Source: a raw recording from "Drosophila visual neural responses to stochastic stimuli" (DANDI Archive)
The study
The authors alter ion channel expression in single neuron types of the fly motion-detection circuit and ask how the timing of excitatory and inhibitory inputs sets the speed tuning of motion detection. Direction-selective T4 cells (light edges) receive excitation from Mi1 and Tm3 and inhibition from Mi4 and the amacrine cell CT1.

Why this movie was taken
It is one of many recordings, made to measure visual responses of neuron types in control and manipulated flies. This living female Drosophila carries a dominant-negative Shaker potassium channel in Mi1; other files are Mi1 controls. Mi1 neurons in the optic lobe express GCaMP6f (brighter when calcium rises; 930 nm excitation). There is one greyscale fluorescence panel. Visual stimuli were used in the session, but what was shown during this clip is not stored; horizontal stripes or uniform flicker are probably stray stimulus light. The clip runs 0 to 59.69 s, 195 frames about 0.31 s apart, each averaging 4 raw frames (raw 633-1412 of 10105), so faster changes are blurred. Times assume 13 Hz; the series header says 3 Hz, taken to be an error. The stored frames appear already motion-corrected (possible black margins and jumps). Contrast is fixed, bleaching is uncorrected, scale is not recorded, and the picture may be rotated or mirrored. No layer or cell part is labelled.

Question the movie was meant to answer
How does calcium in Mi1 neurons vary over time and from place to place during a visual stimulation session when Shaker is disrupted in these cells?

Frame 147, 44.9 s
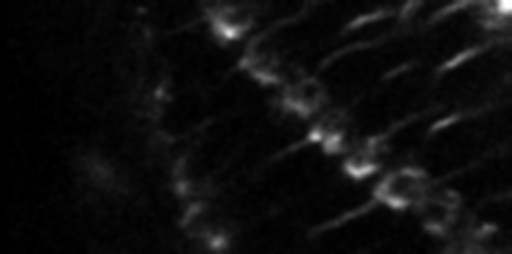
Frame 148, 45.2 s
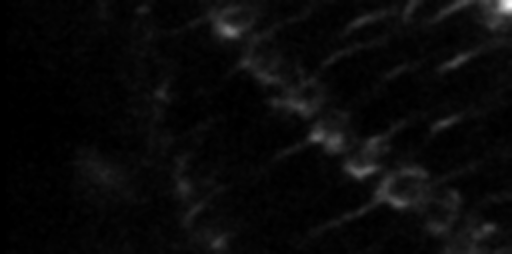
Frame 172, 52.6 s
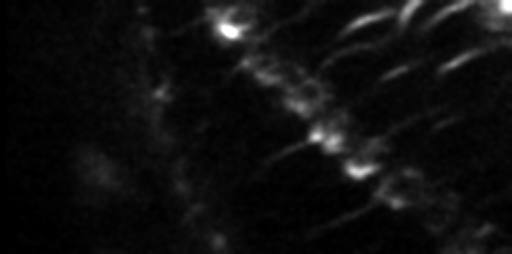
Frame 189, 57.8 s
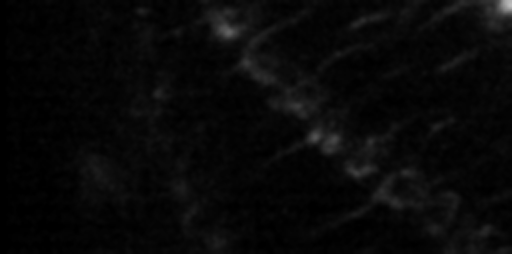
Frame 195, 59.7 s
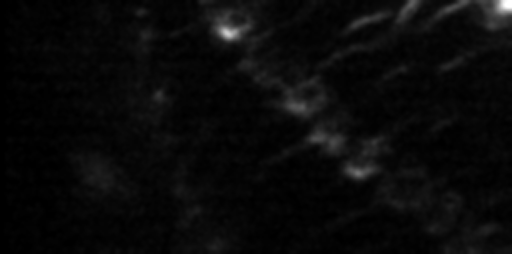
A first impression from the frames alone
One Mi1 column loses calcium while others in the row gain it, and the relation later reverses. Seen: after the shared low at 47.7 to 48.0 s, the clump and V-shaped arbor brighten by 48.9 to 49.2 s while the ring and its neurite become fainter than at the low. From 52.6 to 53.2 s the ring at least doubles while the clump loses about a fifth. The ring is again fainter at 59.7 s than at 57.8 s, while the clump and V-shaped arbor are brighter. Excitation change or bleaching cannot produce opposite signs in one plane. Inference: the ring's deepest low falls in the clump's active phase, not in the shared low. Its column may therefore see local darkness, or may be suppressed through a receptive-field surround by activity elsewhere. The movie cannot separate these.

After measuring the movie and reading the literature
Mi1 arbors brighten at different times, without shown suppression
In one fly, a quiet Mi1 arbor dims while others in its row brighten, but this recurs in a ten-second rhythm, the arbor mostly just returns to its usual floor (its average fell below its level at the shared low in only 2 of 6 cycles), and whether neighbours suppress it cannot be tested without the missing stimulus record.

What cannot be tested comes first: the stimulus is not stored, receptive fields were not mapped and axial motion was not measured, so the cause of these changes is untested.

Mi1 is a columnar neuron whose calcium rises with local brightening (established knowledge). The opposite changes the first reader saw are real in 3 of 3 intervals. From 47.7 to 49.2 s the clump rises from 146 to 468 and the ring falls from 74 to 53; from 52.6 to 53.2 s the ring goes from 136 to 293 while the clump falls 18%; from 57.8 to 59.7 s they diverge again. Registration keeps the signs. Bleaching cannot do this.

The stronger claim, that the ring sinks below the shared low while others are active, holds in 2 of 6 cycles. At 47.7 s the ring is still descending from its previous response: 183, 134, 101, 74, then 54 at 48.0 s. It reaches about the same floor after each bout.

The event sits inside a rhythm. In this movie 23 of 31 spots keep their phase at 10 s and none does at three other periods; the ring is nearly exact (vector strength 0.99), the clump is not (0.75). The clump leads the ring in 5 of 6 cycles, by 2.7-4.2 s, and not in the sixth. So they are often, not always, out of step. A control fly has the rhythm in 19 of 41 spots, four with consistent offsets of 2.0-3.8 s, but these are not shown to be neighbours in one row. Other movies have it in 2-6 spots.

Is the ring suppressed? The evidence is mixed. In its quiet state ring and clump rise together (r +0.47, 5 of 6 windows), but this disappears after local background (+0.03) and becomes -0.30 after the V-shaped arbor is removed. That last number goes against my reading. It was chosen after the fact, and a gradient of drive along the row would also give it. Suppression below about 15% would have gone unnoticed.

Could the raw data handling have produced it? Averaging four frames and smoothing blur fast changes and mix neighbours, which favours positive correlation; they cannot make opposite signs. A 60-s excerpt gives only six cycles.

The best account is a 10-s stimulus schedule reaching arbors at different times, with the ring returning to its floor. This is inferred. The nearest opened paper, PMC13211874, already shows Mi1 light responses, return to baseline and inhibitory feedback. The source paper could not be opened. What remains is one fly's example, of low interest.

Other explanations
1) Surround or lateral suppression of the ring: about 0.12 as a contributor. For: partial r -0.30 given V, -0.33 given V, dark patch and background; ring below its shared-low value in 2 of 6 cycles; clump falls when the ring switches on in 5 of 6 cycles (568 to 393, 503 to 330, 337 to 385, 550 to 342, 311 to 264, 497 to 389), equally expected from a changing stimulus; C2 feedback lowers Mi1 gain (PMC13211874). Against: raw r positive in 5 of 6 windows; no consistent dip below the floor. The partial correlation is post hoc, from serially dependent frames, and follows from V being correlated with both, as a spatial gradient of drive would give. Suppression under about 15%, or any hidden below the indicator's floor, is not excluded.
2) Luminance decrease at the ring's own receptive field: a form of the best account; untestable here.
3) Focus or motion: about 0.04. Shift SD 0.44 and 0.31 px; ring image in quiet versus bright frames r 0.83, between two quiet periods 0.954. Axial motion not measured.
4) Bleaching or excitation change: excluded for opposite signs in one frame.
5) Shaker effect: not supported, since a control shows the rhythm and offset spots; effect size between genotypes not testable.
6) Spontaneous or behavioural state: about 0.05, because of regular timing.

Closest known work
Nearest opened: PMC13211874 (passages). Same: Mi1 GCaMP6f rises at light onset and returns to baseline at offset; receptive fields mapped with noise bars; C2 feedback lowers Mi1 gain. Differs: known stimuli, averaged cells, no comparison of simultaneous arbors. What is left as new: only a single-fly example of differing timing, with no new mechanism. PMC12672718 (passages): columnar receptive fields including Mi1; antagonistic surround highlighted for L3 and Mi4. Differs: modelling and replotted data. PMC6079023 (passages): driving L1 lowers Mi1 calcium, so it can fall below rest. Differs: optogenetic, not between columns. PMC11450186 (passages): spatial pooling of luminance by Tm neurons; no Mi1 passage returned. PMC10882054 (abstract only): variable function between columns in Tm9. Local retinotopic responses of columnar medulla cells are established knowledge.

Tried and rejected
Withdrawn after rechecking: 'stable relative phases' of clump and ring (clump vector strength 0.75, one of six cycles without a lead); early phase offsets up to 3.7 s in this movie, as 0 of 23 consistent spots passes 1.3 s; and the raw positive ring-clump correlation as decisive evidence against suppression, since it vanishes after local background (+0.03) and reverses after V (-0.30). Neurite readouts disagree: crude r -0.26, using a background that follows the clump (r +0.68); flank-corrected r +0.18, p 0.16; ring lobe r +0.36, p 0.007 (permutation ignores serial dependence). Winner-takes-all antiphase (slow r only -0.13). Same-subject movie as replicate: different field, weak modulation.

